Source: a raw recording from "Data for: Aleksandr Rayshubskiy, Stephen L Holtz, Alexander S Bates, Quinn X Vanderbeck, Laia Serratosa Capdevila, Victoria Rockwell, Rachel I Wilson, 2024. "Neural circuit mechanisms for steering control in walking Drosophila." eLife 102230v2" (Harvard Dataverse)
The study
The paper concerns neural control of steering in walking flies. This part of the deposit holds 177 two-photon trials of the central complex, from four experimental and four control flies.

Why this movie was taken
It is one trial of many, not chosen for what it shows. Experimental fly 17, trial 33, inferred to be tethered on a ball. Inferred from labels: GCaMP6f in E-PG compass neurons (60D05) and the ATP-gated channel P2X2 in P-EN1 neurons, which puffs (presumably ATP) were meant to activate; controls lack the P-EN1 driver. Top: green, inferred GCaMP6f; magenta, red detector, source unknown. Bottom: green dF/F of the same field, black-red-yellow-white for 0 to 2.6, relative to each pixel's 20th percentile. Inferred puffs at 6.1, 21.0, 34.3 and 49.2 s (unlabelled rig channel). 250 frames, 0.2421 s each, 0 to 60.5 s. Each frame averages 3 volumes of 16 planes, so depths overlap. Smoothed, no motion correction: brain movement can alter dF/F, and dim areas may be noisy. Neuropil not named (possibly ellipsoid body, oblique); scale and orientation unknown; walking not shown.

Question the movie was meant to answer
Does the green signal change over the trial, where, and is any change related in time to the puffs?

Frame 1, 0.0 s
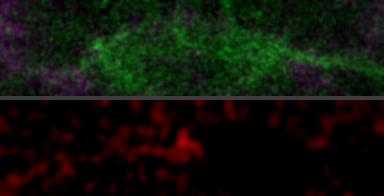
E-PG compass neurons hold the fly's sense of heading in a recurrent loop. In other work, their dendrites tile the ellipsoid body ring, where a local "bump" of activity moves as the fly turns, and their axons carry that heading to the protocerebral bridge and the gall (PMC5440168). P-EN1 neurons pick up the heading signal in the bridge, probably receive turning velocity in the noduli (PMC9477501), then project back to the ellipsoid body with an offset, pushing the bump around the ring. Inhibition keeps one bump dominant.

The experiment apparently puts the ATP-gated cation channel P2X2 into P-EN1, so a puff of ATP should depolarise those cells and drag or re-form the E-PG bump elsewhere, giving the fly a false heading without a real turn. GCaMP6f reports the resulting calcium in E-PG cells.

No puff has yet come, so this is the starting state. E-PG arbors fill a broad, arched neuropil, possibly the ellipsoid body seen obliquely and cut off by the field, with a thin process tapering from one flank. Their calcium is low but uneven: the strongest rise, still modest, lies near the middle of the arch, while the half bearing that process sits near baseline. This may be a weak bump, but one noisy frame cannot establish that; scattered rises outside the arch are probably noise.

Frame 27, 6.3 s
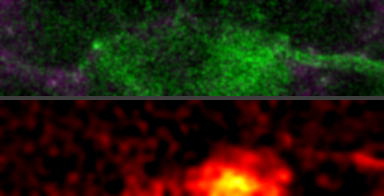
E-PG cells in the half bearing the thin process have just become strongly active, within a few tenths of a second of the inferred 6.1 s puff. GCaMP6f there climbs from near baseline to well over double its resting level, peaking deep in the arch at the edge of the field, while the opposite half stays low. ATP has probably opened P2X2 in a subset of P-EN1 cells, wherever the puff reached them, and their excitation of E-PG partners, shown in other work (PMC5440168), builds a new bump here; recurrent excitation could then strengthen it while inhibition keeps rivals down.

Before this, a weak rise persisted for about four seconds between the middle and the opposite flank, which favours a faint real bump over noise. By 5.3 s it had become diffuse and the process-bearing half had lifted slightly, but that lift had faded again by 5.8 s. Calcium also appears raised along part of the process, perhaps in E-PG neurites. A spontaneous bump shift or a puff-evoked turn could contribute; brain movement is less likely, since the rise is one-sided and the rest of the tissue barely shifts. One puff cannot settle it.

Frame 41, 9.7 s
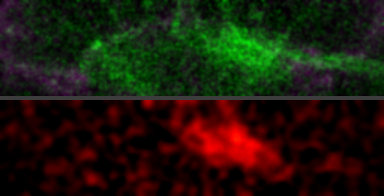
E-PG activity keeps building after the puff, then declines while travelling along an arc through this half of the arch, more like a moving compass bump than a fixed response fading in place. GCaMP6f peaks between about 6.6 and 7.3 s, far above 2.6 dF/F deep in the process-bearing half. The process brightens with it, strengthening the case that active E-PG neurites run there. By 7.8 s the deep signal has dropped; at 8.0 to 8.5 s activity strengthens again farther out, toward the flank below the process, and by 9.2 to 9.7 s a weaker band lies along the outer margin, swinging back toward the middle while the deep region and process are near baseline.

GCaMP6f usually decays within about a second, so this late, displaced signal probably reflects continuing activity in successive E-PG neighbours, sustained by recurrent excitation. An arc is what a bump rotating along an obliquely seen ring would trace. Residual P-EN1 drive or the fly's own turning could be moving it. The opposite half stays low, as a single dominant bump predicts. The tissue itself shifts sideways by less than 1% of the arch's width, so lateral movement does not explain the travel.

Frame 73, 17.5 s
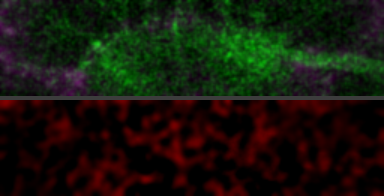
The strong E-PG activity that followed the puff ends here, and the compass network falls back to a weak, intermittent state. The band along the outer margin fades steadily from about 9.5 s and is gone by 10.9 s, when most of the process-bearing half sits at or below its baseline. That decline takes more than a second, slower than GCaMP6f itself requires, so these cells probably wound down gradually as P-EN1 drive or recurrent excitation waned.

The same half then rises weakly from about 12 to 14.3 s and more clearly at 16.3 to 17.0 s, with a return to baseline between them and again at 17.5 s. No puff is inferred here, so E-PG cells in this region can be active without one, which tempers the case that ATP alone drove the earlier response. No clear rival bump appears in the opposite half. The bump may have weakened, since its amplitude varies with turning speed in other work (PMC5440168), or moved to arbors outside the field. Slight brain movement could add to the flicker.

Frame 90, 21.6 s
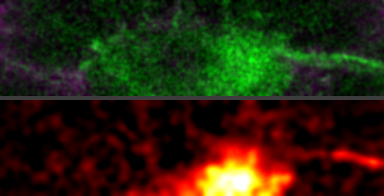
E-PG cells deep in the process-bearing half fire strongly again just after the second inferred puff, in nearly the same place as after the first. At 20.9 s this region is still at or below baseline; it lifts at 21.3 s, and by 21.6 s, 0.6 s after the inferred puff, GCaMP6f at its core is near the top of the scale. Unlike the first time, no local rise comes beforehand, so the repeat strengthens the case that ATP drives P-EN1 cells, which then recruit these E-PG partners. Controls lacking the P-EN1 driver would still be needed to exclude a pressure or movement effect.

From 19.0 to 20.2 s, a faint rise lies in the opposite half while the process-bearing half is quiet, possibly a weak bump there. It has largely faded before the puff, and the opposite half does not drop further as the response builds, so this onset gives no sign that a rival is being suppressed. The outer part of the process brightens as a thin line, probably active E-PG neurites carrying the same signal out of the neuropil.

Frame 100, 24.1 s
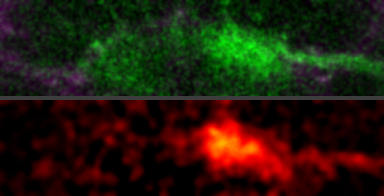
The E-PG response to the second puff builds, then moves and weakens, repeating the sequence seen after the first. GCaMP6f peaks at 21.8 to 22.4 s, when E-PG arbors deep in the process-bearing half exceed 2.6 dF/F and the process brightens along its length. From 22.6 s the active zone shifts toward the flank below the process, then along the arch's outer margin. By 24.1 s only a moderate oblique band remains there, reaching back toward the middle, and the deepest arbors are near baseline.

The first cells have thus quietened while their neighbours stay active, as expected of a bump handed along the ring. Fading P-EN1 drive, with its offset projections and recurrent excitation, could produce this. The repetition of the same arc makes a chance turn by the fly a less likely cause, though a turn evoked by each puff remains possible. The opposite half stays low, consistent with inhibition of rivals. The process lights up as one thin strand at the peak and more broadly and weakly later, without the rest of it dimming, so different E-PG neurites probably carry the two phases.

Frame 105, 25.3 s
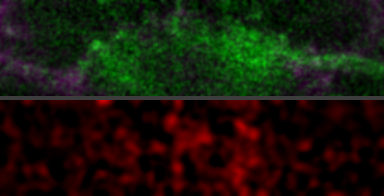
The second E-PG response ends here, dying in place rather than travelling further round the arch. The active arbors near the outer margin hold at a moderate level until 24.3 s, weaken at 24.5 s, then drop to a faint rise by 24.8 s, and by 25.3 s only patches near the noise level remain. The process loses its rise over the same period, as expected if its neurites belong to these cells.

A plateau followed by a fall within about half a second, close to the limit set by GCaMP6f decay, suggests that firing was sustained and then largely stopped. Probably P-EN1 drive fell below what recurrent excitation needed to hold the bump against inhibition. The response lasted almost 4 s after the inferred puff, compared with almost 5 s the first time, when the last band faded more gradually.

No clear bump replaces it: the opposite half and the middle show only weak, scattered rises. The arch keeps its outline, so large brain movement is an unlikely cause of the loss.

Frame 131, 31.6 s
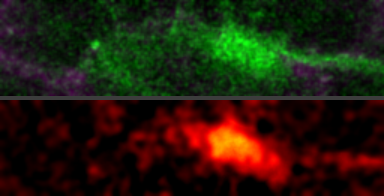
E-PG cells in the process-bearing half become active again without an inferred puff, in two bouts separated by a lapse. GCaMP6f rises weakly at 26.2 s, strengthens by 27.5 s, fades to near baseline by 29.4 to 29.9 s, then returns at 30.6 s and is stronger still at 31.6 s, more than doubling its resting level. The process brightens with both bouts, again suggesting that it carries neurites of these cells.

The second bout also moves. At 30.9 s it spans the interior and the flank below the process; by 31.6 s the flank has weakened and activity is concentrated along the outer margin, reaching toward the middle. This is the same path as the late phase of both puff responses, so a fresh puff is not needed to carry the bump along it. The compass loop can therefore probably form and move a bump here unaided, perhaps as the fly walks or turns, although residual ATP could contribute. The opposite half stays low, as a single bump predicts.

The silence at 25.3 s now looks like a brief lapse. Because this activity precedes the inferred 34.3 s puff, a response there must be judged against an already active region.

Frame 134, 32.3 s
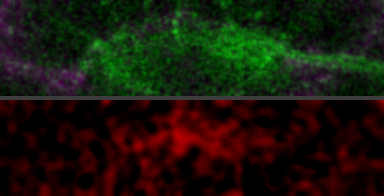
The unprompted E-PG bout collapses, and the compass loop returns to a weak state about 2 s before the next inferred puff. E-PG arbors near the outer margin of the process-bearing half hold their calcium at 31.8 s, weaken by 32.1 s, and keep only a faint rise at 32.3 s. GCaMP6f in the process fades alongside, being nearly gone at the end, again as expected if its neurites belong to these cells.

This drop within about half a second, near the GCaMP6f decay limit, resembles the end of the second puff response, though not the slower fade of the first. Abrupt shutdown therefore needs no recent puff and probably reflects the loop itself, with recurrent excitation falling below what can hold a bump against inhibition.

The faint remainder lies nearer the middle of the arch, so the bump may have slid that way while weakening, though it barely exceeds noise. No rival appears in the opposite half. The caution about an already active region now matters less, unless activity returns before 34.3 s.

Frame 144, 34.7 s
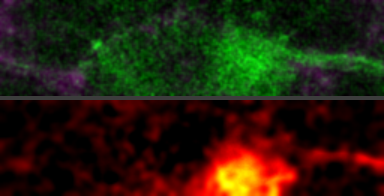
E-PG cells deep in the process-bearing half fire strongly for a third time, within about 0.4 s of the inferred 34.3 s puff. GCaMP6f there jumps from a faint rise at 34.3 s to well over double its resting level at 34.7 s, and the process brightens too. Three responses that begin in nearly the same deep region suggest that its site is set by which P-EN1 cells the ATP reaches and by their E-PG partners, rather than by a chance turn.

The unprompted bump also returned after its collapse. Activity is minimal at 32.6 s, then revives along the outer margin to roughly two thirds of its earlier strength at 33.3 s, spreads weakly toward the flank below the process by 33.8 to 34.0 s, and has nearly faded at 34.3 s. The deep site itself stays quiet throughout, so the loop had not already moved there, and the steep rise comes only after the puff. The opposite half stays low. A puff-evoked turn or pressure effect remains possible.

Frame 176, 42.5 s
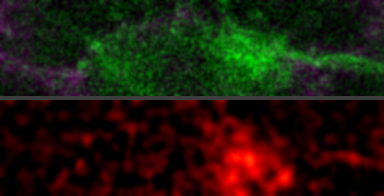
The third puff response peaks and fades, but E-PG activity then revives twice in the same half, so the compass loop keeps favouring this sector without another inferred puff. Deep E-PG arbors keep building past 34.7 s, exceed 2.6 dF/F at 35.2 to 35.5 s, about a second after the puff, and fall to less than half by 36.0 s. By 36.7 to 37.4 s only a faint rise is left, sooner than before. Activity is strong again at 37.9 to 38.6 s, sags from 39.8 s to a low at 40.6 s, climbs by 41.3 s to about half the size of the puff response, and has roughly halved by 42.5 s.

Both revivals lie nearer the outer margin, again beyond the deep puff site. Here a lull separates the two positions, so a smooth handover between neighbours is less clear than after the second puff. Unprompted bouts so far stay well below the puff peaks, but they overlap with the early rise of a response, so timing and deep onset are better evidence than strength alone.

Recurrent excitation probably rebuilds the bump, with its gain perhaps varying with walking, though lingering ATP could contribute. The opposite half stays low.

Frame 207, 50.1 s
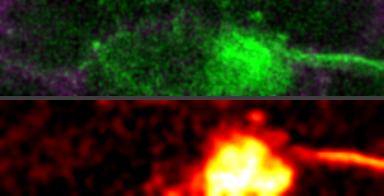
E-PG cells in the process-bearing half respond strongly to a fourth puff, this time on top of a bump already present there. Their activity lapses by 44.9 s, revives by 46.2 s, is moderate through 47.6 s, dips at 48.1 to 48.4 s and climbs again by 48.8 s, before the inferred 49.2 s puff. At 49.6 s the rise is first strongest around that existing bump, in the interior and on the flank below the process; by 50.1 s, 0.9 s after the puff, GCaMP6f approaches the top of the scale across a broad area that now includes the deep arbors recruited by earlier puffs.

P-EN1 drive has therefore probably recruited the deep E-PG cells alongside the active ones, enlarging the bump rather than summoning it from elsewhere. This trial's puffs do not test whether ATP can pull a bump across the ring. The opposite half stays low, with no measurable drop.

The process brightens along one thin strand, and a small spot beyond the arch lights up with the arbors, as both did in earlier puff responses; they are probably active E-PG neurites.

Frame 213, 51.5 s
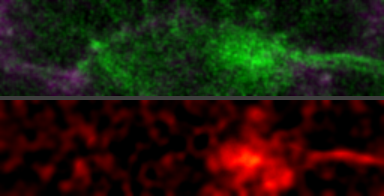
E-PG activity peaks and then collapses within about a second. GCaMP6f exceeds 2.6 dF/F across the deep arbors and interior at 50.3 to 50.5 s, just over a second after the inferred puff, roughly halves by 51.0 s, pauses briefly, and is only a modest rise by 51.5 s. A drop this steep means many of these cells probably stopped firing together as P-EN1 drive ended.

The deep arbors fall first. What remains at 51.0 to 51.3 s sits in two foci, one slightly outward of the deep core and one on the flank below the process, so the bump starts along the path seen earlier but does not yet reach the outer margin. By 51.5 s the remaining activity is about as strong as the bump that preceded the puff, so the loop may simply be returning to its earlier state once the extra drive is gone. The opposite half shows no clear rival.

The small spot beyond the arch rises and falls with the arbors, as expected of an active E-PG neurite.

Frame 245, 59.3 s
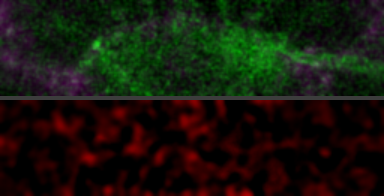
E-PG cells in the process-bearing half keep forming and losing a bump with no further inferred puff. What was left of the fourth response vanishes at 52.0 to 52.2 s. GCaMP6f rises again at 53.7 to 53.9 s, lies as an oblique band nearer the outer margin by 54.2 to 54.7 s, and lapses by 55.2 s. It returns from 56.4 s slightly deeper with a focus on the flank below the process, is strongest at 56.9 to 57.3 s, flickers weakly at 58.1 s, and is near baseline from 58.3 to 59.3 s. Silences of one to two seconds between bouts show that the loop recovers quickly.

Recurrent excitation probably rebuilds the bump whenever its gain recovers, perhaps with bouts of walking, though lingering ATP is possible. The weak activity at 58.1 s lies deep, so deep position alone does not mark a puff response; the steep, large rises timed to all four puffs do. The process brightens with each bout in the same modest proportion to the arbors as before, as expected if it carries neurites of these cells. The opposite half shows no clear bump.

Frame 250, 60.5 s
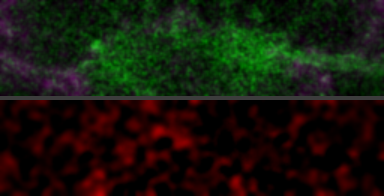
E-PG cells end the trial in the compass loop's weak state, with no clear bump anywhere in view. The process-bearing half stays near baseline. GCaMP6f rises faintly around the middle of the arch from about 60.0 s, touching the process-bearing half at 60.3 s, but the patches move between frames and barely exceed those outside the arch. They could be a weak bump drifting there, or noise.

The opposite half is just as quiet now, with no strong bump to suppress it, so its quietness during the puff responses says little about inhibition.

Over the trial, E-PG calcium rose steeply in the deep process-bearing half within about a second of all four inferred puffs, as expected if ATP excites P-EN1 cells that drive these partners. Bouts also arose there between puffs, so the loop probably favours this sector anyway. In one trial from a fly lacking the P-EN1 driver, seven inferred puffs were followed by no local rise, which argues against a pressure effect, although its E-PG cells were quiet throughout. Walking records would still be needed to separate P-EN1 drive from puff-evoked turning.

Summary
E-PG compass neurons form a recurrent ring in which, in other work, excitation sustains one local bump of activity, inhibition limits rivals and P-EN1 cells shift the bump as the fly turns. Here E-PG calcium began low, with at most a faint bump from the middle of the arch toward the half opposite the process. Within about a second of each inferred puff (6.1, 21.0, 34.3 and 49.2 s), E-PG arbors deep in the process-bearing half became strongly active, probably because ATP opened P2X2 in P-EN1 cells that excite them. The first two responses then travelled along an arc, past the flank below the process to the outer margin, and lasted 4 to 5 s; the third faded sooner in place, and the fourth, built on an existing bump, collapsed between 50.5 and 52.2 s. Between puffs the same half formed bouts without a new puff, weakly at 12 to 17 s and more strongly at 26.2 to 34.0, 37.9 to 48.8 and 53.7 to 57.3 s, with lapses. The opposite half stayed low, and the network ended near baseline at 60.5 s.

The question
Yes, GCaMP6f in E-PG cells changes strongly, almost entirely in the process-bearing half and along the process. Steep, deep rises follow all four inferred puffs, seen at 6.3, 21.6, 34.7 and 50.1 s. The second is cleanest, since that region was at or below baseline at 20.9 s. Weaker activity also arises without puffs (31.6, 41.3, 54.2 s), but local peaks there stay at about half the puff responses or less. Timing is thus answered fairly clearly, cause partly. Sideways brain movement is too small, under 1% of the arch's width, to explain the rises; depth shifts were not measured. In one driver-lacking fly, seven puffs gave no local rise, though its E-PG cells were quiet anyway. In another experimental fly, most puffs lit a similar deep site within a second, once while the bump had been on the other side, although that fly also showed one equally large bout with no logged puff. Together these favour P-EN1 drive over pressure or movement. Without walking records, a puff-evoked turn cannot be excluded.

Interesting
First, puff responses reach deep arbors, whereas most unprompted bouts lie nearer the outer margin (21.6 versus 31.6 s), and activity moves between these places along the same path with or without a fresh puff. ATP may pull the bump beside the sector the loop favours, after which it returns, through offset projections or a corrective turn. I am fairly sure of the path, less of the mechanism, since the deep site is cut off by the field and depths overlap. Plane-by-plane imaging of the whole ring with walking recorded would test it.

Second, some bouts with and without puffs end within about half a second (24.3 to 24.8, 31.8 to 32.3 s), though the first puff response faded over more than a second. The loop may have a threshold below which a bump collapses. Confidence is moderate for the drops, low for the threshold; graded ATP doses, a faster indicator and walking records could test it.

Third, bouts keep returning to one half and become commoner as the trial goes on: the interior there was moderately active (dF/F above 0.4) for 7% of the quiet stretch after the first puff, 61% after the second and 87% after the third, then 35% after the fourth. Lingering ATP, a change in walking or a steady heading could explain this. The trend is clear here, its cause unknown; trials without puffs, with a rotating visual cue, would distinguish these.

